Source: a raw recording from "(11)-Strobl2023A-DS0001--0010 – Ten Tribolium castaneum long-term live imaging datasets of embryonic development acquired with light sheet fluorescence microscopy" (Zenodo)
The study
The archive holds recordings of ten untreated transgenic red flour beetle embryos, filmed by digitally scanned light sheet microscopy during blastoderm formation. Six express mRuby2-tagged alpha-tubulin; four express it together with H2B-mEmerald. Nothing was perturbed.

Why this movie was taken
It is one recording of the collection, not chosen for a particular event. It shows one living, dechorionated embryo of the Ub alpha-tubulin-mRuby2 #2 line (homozygous; line inferred from the paper). Grey is mRuby2-tagged alpha-tubulin (microtubules and free tubulin), polyubiquitin promoter; there is no nuclear marker. The long axis is vertical; which end is anterior and which side faces the camera are unknown. Filming starts about 15-16 h after egg laying (mostly at 20 C): 41 frames, 6 min apart, 0 to 240 min, about 1.29 µm per pixel. Each frame is a z maximum projection from one direction, so depth and the far side are lost, and events shorter than 6 min can be missed. The preview was intensity-adjusted, possibly per time point, so brightness is not quantitative. The right side is dimmer, probably from one-sided illumination. Very bright stationary surface patches are leftover autofluorescent chorion. Time stamp and scale bar are blacked out.

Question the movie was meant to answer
How does the tubulin signal across the embryo surface change in pattern, number and spacing over these 4 h, and does it change everywhere at once?

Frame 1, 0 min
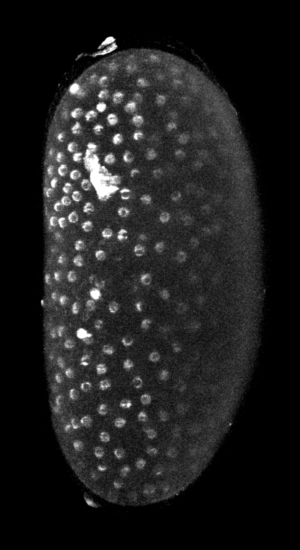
This is a Tribolium embryo while it is still a syncytium: many nuclei share one yolk-rich cytoplasm without complete cell membranes between them. Each nucleus travels with its own island of cytoplasm, centrosomes and microtubules, together called an energid. In beetle embryos generally, energids multiply inside the yolk, move to the surface and divide there several more times before membranes enclose them as the cellular blastoderm. Tagged tubulin follows this cycle: microtubules surround the interphase nucleus, are rebuilt into a spindle to separate the chromosomes, then form again around each daughter. The recording probes how often this happens, how the energids space themselves, and whether division is simultaneous or sweeps across the egg.

The energids have already reached the surface but are still sparse, separated by broad stretches of cytoplasm with only diffuse tubulin. They look more crowded along one flank, but the curved flank is foreshortened and the opposite one gives weak signal, so a real difference in density is uncertain. Many form rings or crescents around a dark centre, probably nuclei excluding tubulin within a microtubule shell. Others are compact and crossed by a dark band, which could be spindles whose chromosome plate excludes tubulin. Without a nuclear marker this staging is tentative, but the mixture suggests that the energids are near mitosis and not all in exactly the same phase.

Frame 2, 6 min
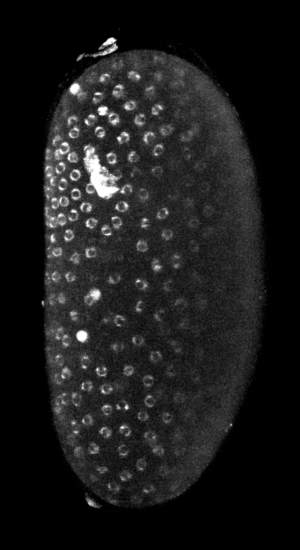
Most energids now seem to be in interphase or prophase, with the nucleus enlarging and its centrosomes perhaps already parting. Across the better-lit surface, the compact, partly filled bodies have given way to wider, thinner tubulin rings around clearer dark centres, as expected if a swelling nucleus excludes tubulin and pushes its microtubule shell outward. Several rings are thickened at two roughly opposite sides, probably where the centrosomes nucleate microtubules, which would prepare a bipolar spindle.

The energids have not doubled: their number and spacing are about the same, with only modest shifts in position. This weakens my earlier reading of the banded bodies as metaphase spindles, since most should have produced daughter pairs by now; many were more likely nuclei in early interphase. A few still look banded or paired, so the energids are not perfectly in step, but the same ring form from end to end suggests similar cell-cycle timing, with no clear mitotic wave yet.

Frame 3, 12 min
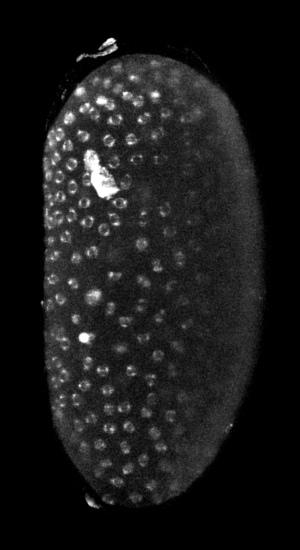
Most energids are now probably passing from prophase into prometaphase. Many microtubule rings that were fairly even have become bipolar, with tubulin concentrated in two opposite caps around a still-dark centre, sometimes drawn out between them. This is expected when separated centrosomes on either side of the nucleus nucleate more microtubules, and it strengthens the earlier idea that they were preparing spindles. The axes point in varied directions.

Timing now differs slightly. Nearer the upper pole, and in parts of the middle and lower surface, several energids are compact and filled, consistent with microtubules invading the former nuclear space to build a spindle, while the upper flank largely keeps open rings. Curvature at the pole could exaggerate this, so it only hints at a wave.

The energids have not clearly doubled. The egg surface has drawn back slightly from the upper pole, and nearby energids have shifted with it, possibly through contraction of the cortex or yolk.

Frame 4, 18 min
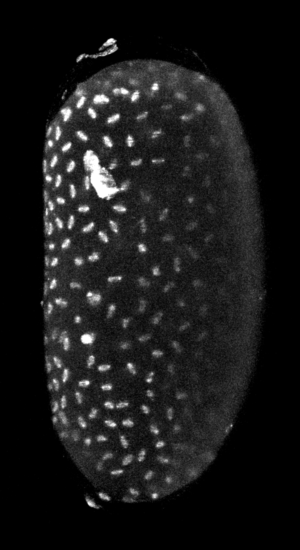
Nearly all energids have now entered mitosis. Within 6 min the tubulin shells have collapsed into compact rods with no dark centre, as expected if the nuclear envelopes opened and microtubules invaded to build spindles. Many rods lie along the axis joining the two caps seen before, supporting the view that those caps were centrosomal poles. Most spindles lie parallel to the surface, which would keep both daughters in the cortical layer, but they share no common direction within it.

Each ring has become one rod, so the energids have not yet doubled. Most are probably in metaphase or early anaphase; one near the upper patch of chorion has a dark cross-band where a chromosome plate would lie, while a few thin rods may be further along. The upper flank has caught up, so any wave crosses this surface with a lag of only minutes.

The egg surface has drawn in further at the upper pole and slightly at the lower, possibly a contraction linked to the cycle.

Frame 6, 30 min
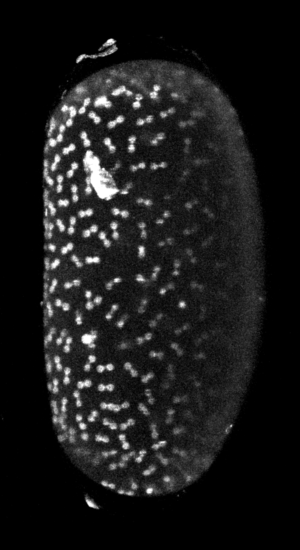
The energids have now finished separating their chromosomes, and almost every spindle has produced two daughters in a single, nearly synchronous round. At 24 min the spindles were still single rods, slightly longer and often crossed by one or two dark bands, consistent with chromosome sets parting in anaphase. By 30 min they are dumbbells: two round tubulin bodies, many with a small dark centre that is probably a re-forming nucleus or its chromatin, joined by a faint bridge likely left from the spindle midzone. This points to telophase.

The daughters lie along the former spindle axes, so the cortical population has roughly doubled where the signal is readable, but the daughters remain close pairs and have not yet evened out their spacing. Both ends reached this stage together, so any wave is too short for 6-min sampling to resolve; a few single bodies may be end-on pairs or laggards.

The lower pole drew in slightly further while both ends became rounder, again suggesting cortical or yolk contraction.

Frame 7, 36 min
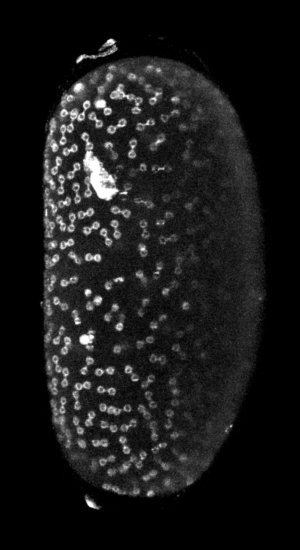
The daughter nuclei are re-forming and being driven apart as the energids leave mitosis. Nearly every compact daughter has opened into a tubulin ring around a clear dark centre, as expected if a sealed nuclear envelope excludes tubulin while the nucleus swells and interphase microtubules surround it. Sisters have moved roughly a fifth farther apart, from about 12 to 14 µm, many still joined by a thin tubulin thread. That thread is probably the compacted spindle midzone, which persists because no membrane has yet cut between them. Midzone elongation or repulsion between the daughters' asters could supply the push.

The number of energids is unchanged, and sisters remain recognisable pairs, so spacing is only beginning to even out. Rings appear from end to end, supporting near-synchrony; a few bodies around mid-egg are still filled, perhaps slight laggards or nuclei seen at another depth.

The upper pole has bulged slightly back out and its energids are easier to see, suggesting that the earlier contraction is relaxing as mitosis ends.

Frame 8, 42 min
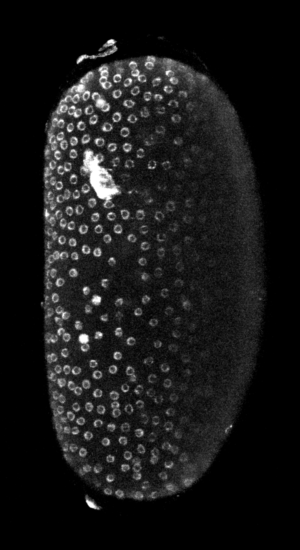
The energids are now in interphase and spreading out as independent units. Nearly all the threads between sisters have gone, so the remaining midzone microtubules have probably disassembled or been severed, and most sister pairs can no longer be told from other neighbours. The tubulin rings have widened around larger dark centres, as expected while nuclei swell by importing protein.

Within 6 min the tight pairs have become a fairly even field, especially toward the upper pole. This needs repulsion between all neighbours, not just midzone push between sisters. In *Drosophila* syncytia, overlapping asters keep nuclei apart, and a similar mechanism is plausible here. Many rings are thicker on one or two sides, perhaps where centrosomes have duplicated or are separating.

There is no sign of a new division. Spacing is still not uniform: energids remain sparser around mid-egg, where a few bodies are still filled. The lower pole and upper shoulder have bulged slightly outward, consistent with continued relaxation after mitosis.

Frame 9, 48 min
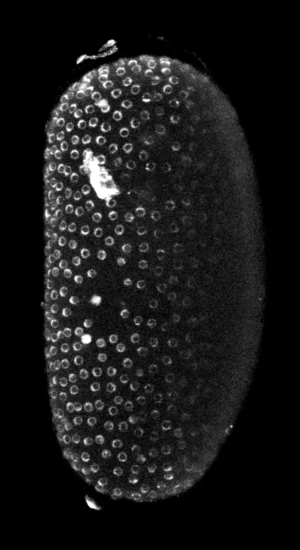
The energids remain in interphase, with their nuclei still growing: the tubulin rings are a little wider around larger dark centres, and nothing suggests another division. Most filled bodies around mid-egg have now opened into rings, so these laggards appear to be catching up. Many rings have become one-sided crescents, possibly because microtubules gather at centrosomes, although the shared direction along the flank suggests that curvature or one-sided lighting contributes.

The energids have not finished evening out. Several around mid-egg have shifted outward toward the flank, the opposite side and the lower half, enlarging a nearly bare area. Individual matches are uncertain, and one faint energid may have sunk out of view. Short-range repulsion alone should tend to fill such a gap, so this weakens my account of uniform spreading. Flow of the cortex or underlying yolk, perhaps as the post-mitotic contraction relaxes, probably also carries energids.

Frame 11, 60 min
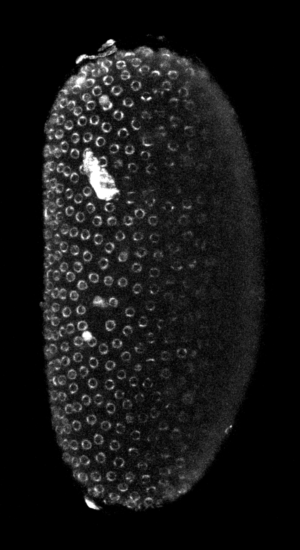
The energids are still in one interphase, with nuclei still swelling: the tubulin rings have become perhaps a fifth wider, with clearer centres, and most remaining filled bodies around mid-egg have opened. One exception has been bright and compact at mid-egg since the first frame, never formed a ring or divided, and is starting to dim; it is either a defective energid or a foreign particle rather than a laggard. Many crescents are now closer to complete rings, some thicker at two opposite sides, possibly as centrosomes separate before the next mitosis. No spindles or new sister pairs are apparent.

The energids have also largely closed the mid-egg gap without dividing. Neighbours above it moved down, those below moved up and those on its dimmer side moved across toward the flank, much of this by 54 min. So the bare area was transient, and my doubt at 48 min about short-range repulsion was too strong: crowded energids pushing into free space would do this, although cortical flow probably contributes. Both poles have extended outward, carrying nearby energids with them and lengthening the egg by about 20 µm, as expected if the mitotic contraction of cortex or yolk is still relaxing.

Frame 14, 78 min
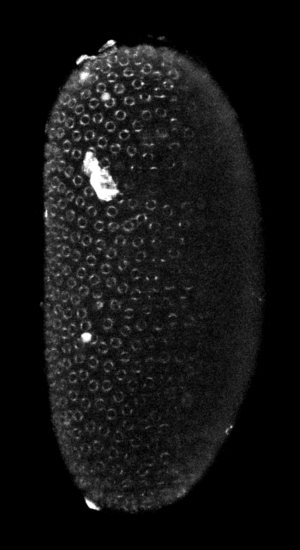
The energids are in a prolonged interphase: 48 min after the last telophase they have formed no spindles or sister pairs, and their number looks unchanged where it can be read. The nuclei are probably still swelling slowly as they import protein and prepare for another mitosis, since many tubulin rings are slightly wider and thinner around dark centres. Some rings keep two thicker sides, but these have not developed into the clear opposed caps that preceded the last division.

The rings become fainter late in the interval, most obviously toward the lower pole. This could mean fewer microtubules around the nuclei or energids sitting deeper there, but brightness alone cannot show it.

Energids between the upper chorion patch and mid-egg have drifted roughly 5-8 µm toward the lower half as a group, further closing the former mid-egg gap. Those just below mid-egg stayed almost still, while those nearer the lower pole drifted about as far again toward that pole. Such coordinated drift supports cortical flow alongside repulsion. The upper pole has extended slightly farther, consistent with slow relaxation.

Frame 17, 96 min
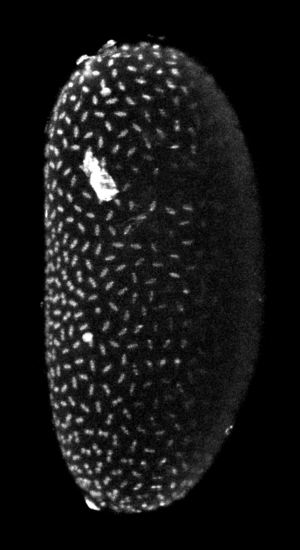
The energids have re-entered mitosis, and this time a short wave is visible. At 84 min those in the lower half and along the mid-egg flank already had compact, often two-capped bodies, probably spindles assembling after nuclear envelope breakdown, while those toward the upper pole were still open rings. By 90 min nearly all readable energids had spindles, lying in varied directions along the surface. At 96 min the upper and mid-egg ones are sharply tapered single rods, probably metaphase, whereas many near the lower pole are split or paired, as in anaphase or telophase.

The lag is roughly one frame, so the population is only starting to double. A travelling mitotic signal such as Cdk1 activation could produce it, as in *Drosophila*. The ring fading seen first at the lower pole was therefore more likely early microtubule reorganisation before mitosis than sinking energids.

Spindles recur about 72 min after the last round, but the poles have not drawn in, weakening the link between mitosis and contraction.

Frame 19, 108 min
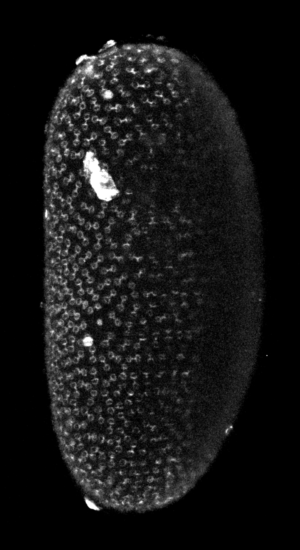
The energids have completed this second observed division and are re-entering interphase. By 102 min the upper spindles had become dumbbells, consistent with telophase, while many daughters in the lower half and on the mid-egg flank were already opening into rings. At 108 min rings fill nearly all of the readable surface, as expected when re-formed nuclei exclude tubulin, so the cortical population has roughly doubled again and energids sit much closer together.

The wave has persisted through mitotic exit. Around mid-egg and toward the upper pole, thin threads, probably spindle-midzone remnants, still join many sisters; in the lower half fewer remain and the rings are more evenly spread. That lag is still about one frame, so the lower energids that led into mitosis also lead out.

As the spindles split, the whole energid layer slid toward the lower pole, by about 15 µm around mid-egg and less near both ends. A shared movement like this is probably a flow of cortex or yolk, so mitotic exit may still move the cortex although the poles shift by no more than about 5 µm.

One compact body near mid-egg neither split visibly nor opened between 96 and 108 min. It appears to be the filled body present there since the first frame, which never formed a clear ring. It contracted to a small body among the spindles and then drifted with its neighbours, which fits an arrested energid or a particle carried within the cortex.

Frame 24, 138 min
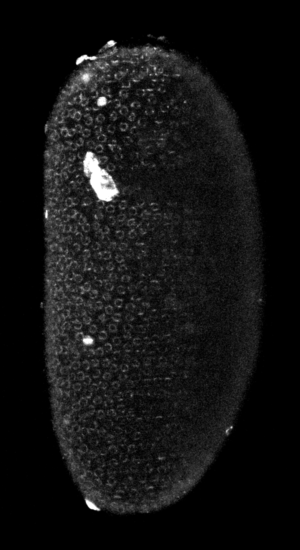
The energids have separated and settled into another interphase, with no spindles or new sister pairs. Most inter-sister threads are gone by 114 min and the last, toward the upper pole, by 120 min, so the midzones were dismantled within about 12 min and the wave's lag can no longer be read. The tubulin rings widen mostly by 120-126 min, then change little, suggesting rapid nuclear swelling followed by slower growth. Sister pairs dissolve into a closer, more even lattice, as mutual aster repulsion would produce.

The rings also thin and fade widely without clear opposed caps, so the fading I linked to approaching mitosis is not a reliable sign of it.

The compact body near mid-egg dims steadily and is gone by 138 min while its neighbours stay. It may have sunk or disassembled; *Drosophila* embryos lose cortical nuclei after failed mitoses (PMC13197460), but the nature of this body remains unproven.

After 114 min the energids converge on the middle of the egg: those near the upper pole drift about 17 µm, two ring widths, toward mid-egg as that pole draws in slightly, while those in the lower half move about 10 µm back the other way. Two opposed streams are more than local repulsion would give, and in the lower half they partly reverse the slide seen in telophase, so the cortex is probably still rebounding from the division.

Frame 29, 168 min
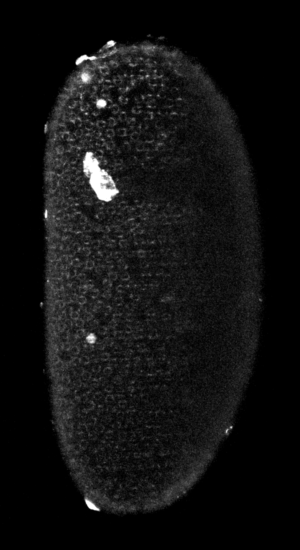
The energids are still in interphase, and this one is lasting longer than the last. Spindles filled the readable surface about 72 min after the first observed round, yet by 168 min, 78 min after the second, no spindles or new sister pairs have appeared. In *Drosophila*, syncytial cycles lengthen as nuclei accumulate and titrate maternal cell-cycle factors; something similar is plausible here.

The nuclei are still swelling slowly: tubulin rings that can be read widen by roughly 10-20% over these 30 min, from about 8 to 9-10 µm across. The rings also become fainter and more angular, and around mid-egg and toward the lower pole many merge into a fine mesh. Microtubules of neighbouring energids may be meeting in the narrow cytoplasm between nuclei. Membrane furrows could lie there too, but tubulin cannot show them, and blurring or depth could contribute.

Near the upper pole, rings stay distinct and become readable farther toward the dimmer flank, while small gaps open, including one beneath the large chorion patch. The convergence toward mid-egg continues weakly from both sides, about 6 µm in all, and stops by about 160 min as the pole relaxes slightly outward again.

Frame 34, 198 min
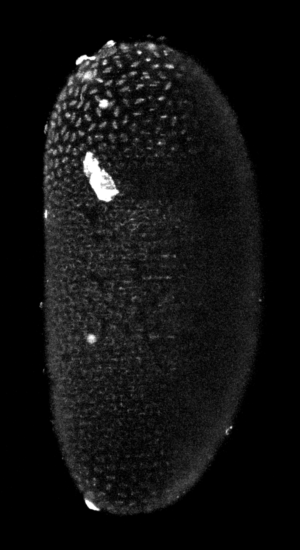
The energids have begun a third observed mitosis, now as a clear wave starting at the upper pole. Through 180 min the whole readable surface stayed in interphase. A few energids near that pole were compacting by 186 min, and by 192 min spindles filled the upper cap. By 198 min they reached the large chorion patch along the flank, so the front advanced roughly 15% of the egg's length in 6 min. At the front, rods give way to smaller filled bodies, probably assembling spindles, then to open interphase rings around mid-egg. No daughter pairs are clear, so numbers have not yet doubled.

The upper energids, which lagged last time, now lead, arguing against a fixed pacemaker. Their spindles recur after about 100 min rather than 72, confirming a longer cycle. In *Drosophila*, Cdk1 waves also slow as cycles lengthen and Chk1 activity rises; that could explain this wider lag.

Some bodies near the lower pole look compact too, perhaps a second front starting.

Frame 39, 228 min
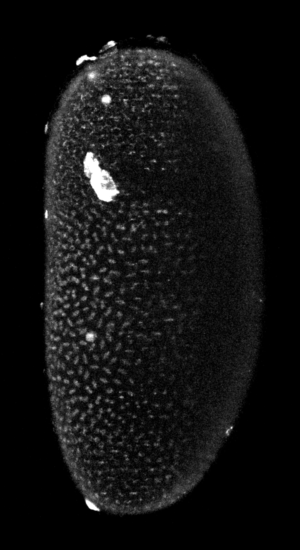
The energids complete the third observed mitosis near the poles as two waves that start near opposite poles and meet beyond mid-egg, confirming the suspected second front. Spindles fill the lower pole by 204 min and spread upward, while the upper front advances about 10% of the egg's length per 6 min, running ahead along the better-lit flank. By 222 min the fronts have met along that flank, nearly two-thirds of the way from the upper pole; farther around the egg the last rings give way to spindles only by about 228 min.

Mitotic exit follows the same paths. Upper daughters are dumbbells at 210 min and linked rings by 216; at 228 min that region is a fine, crowded interphase lattice, the lower pole is largely past its spindle stage, and many mid-egg energids are still single rods. Numbers have therefore probably doubled near the poles but not yet everywhere.

Entry now takes 30-36 min across the egg, against roughly 6 before. Local Cdk1 activation spreading between neighbours, or graded cycle timing, could each produce this. In *Drosophila*, slightly longer cycles in the middle than at the poles give apparent waves that start at both ends (PMC3616919).

From 216 min the energids also part from the meeting belt, those above it moving some 15-20 µm toward the upper pole and those below it several µm toward the lower, while the upper pole draws in by almost 10 µm. Both movements accompany mitotic exit, so cortical flow or contraction may again be linked to it.

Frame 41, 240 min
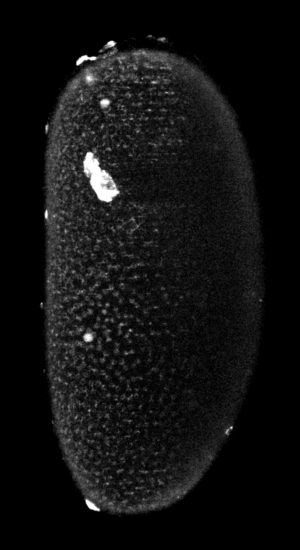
The last energids are now leaving mitosis, completing the third observed division. At 234 min those in upper mid-egg had become closely spaced pairs and small rings, as expected for daughters rebuilding nuclei, while rods and dumbbells persisted somewhat beyond mid-egg. By 240 min that belt holds small, closely spaced bodies, some beginning to open, probably late-telophase daughters. Toward both poles lies a fainter, finer interphase mesh. The readable cortical population has therefore probably doubled throughout, although individual rings are too small and dim to count reliably.

The last belt to exit lies roughly where the two fronts met, so exit follows entry: about 24 min separates upper daughters forming rings from these last ones. This fits each energid running a similar mitotic programme once triggered. Energids on either side of the belt keep parting from it toward the two poles.

Over the recording, near-synchronous division gave way to waves and spacing tightened stepwise. Cycles lengthened from about 72 min everywhere to about 100 min near the upper pole, 115 near the lower and 130-140 in this belt, so the wave reflects cycles that lengthened unequally. Whether membranes are starting to enclose the energids cannot be judged from tubulin alone.

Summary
The embryo is a syncytium whose surface nuclei, each with its own centrosomes and microtubules, divide without complete membranes between them. Tagged tubulin follows each energid from a ring around the interphase nucleus to a spindle, a joined daughter pair and two new rings. Three rounds are visible. In the first, spindles formed by 18 min, pairs by 30 min and rings by 36 min, nearly together. Sisters then lost their connecting threads and spread into a more even field, probably through aster repulsion helped by cortical flow. The second round ran from about 84 to 108 min, with the lower half leading by roughly one frame; as it ended, the energid layer slid about 15 µm toward the lower pole, then converged on mid-egg. After a longer interphase, the third began near the upper pole at 186 min and near the lower pole by about 198-204 min. The two fronts met along the better-lit flank by 222 min and farther around by about 228 min, and the last belt was leaving mitosis at 240 min. Spindles recurred after about 72 min, then after about 100 min near the upper pole, 115 near the lower and 130-140 where the fronts met, perhaps because maternal cell-cycle factors were being titrated.

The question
The movie answers this partly. Pattern is clear: rings become rods, then dumbbells, then rings at 12-36, 78-108 and 180-240 min. Timing is also clear on the readable surface: change is nearly simultaneous at 18-30 min, lags by about one frame at 84-108 min, and sweeps inward from both ends at 186-240 min, with entry taking 30-36 min. Number roughly doubles between successive spindle stages: in three well-lit areas together, about 38, 69 and 141 spindles or energids in the three rounds, with nearest-neighbour spacing falling from about 20 to 17 to 11-12 µm. The last doubling is inferred, because energids are small and dim by then. Exact whole-egg counts, the far side and the dim flank remain unresolved.

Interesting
1. The leading region changed: the lower half led the second mitosis, the upper pole the third. This argues against a fixed pacemaker and could reflect local differences in energid density or Cdk1/Chk1 activity; in a cricket, nuclei in denser surroundings have longer cycles (PMC9259616). Sibling recordings differ too: a late wave entered from both poles in one, but spread from mid-egg in another. I am fairly sure of the switch, but not of its cause. A Cdk1 biosensor with a nuclear marker, plus local warming or a cortical barrier, could separate a travelling signal from graded timing.

2. Cortex and mitosis seem linked, but unequally. The egg shortened by about 23 µm around the first mitosis and re-lengthened by 60 min. In the second, the poles moved no more than about 5 µm while the energids slid about 15 µm. In the third, the upper pole drew in almost 10 µm as energids parted from the last belt. Actomyosin or yolk contraction at mitotic exit could do this. Confidence is moderate; myosin imaging, yolk tracking and ROCK inhibition would test it.

3. One compact body near mid-egg never formed a clear ring from the first frame, dimmed after 54 min, condensed again among the spindles at 96 min without visibly dividing, and vanished by 138 min. It may be a defective energid, since *Drosophila* embryos lose cortical nuclei after failed mitoses (PMC13197460), or a foreign particle. Confidence is low, and its identity between frames is inferred from position; full z-stacks with H2B, or laser damage to single nuclei, would test this.

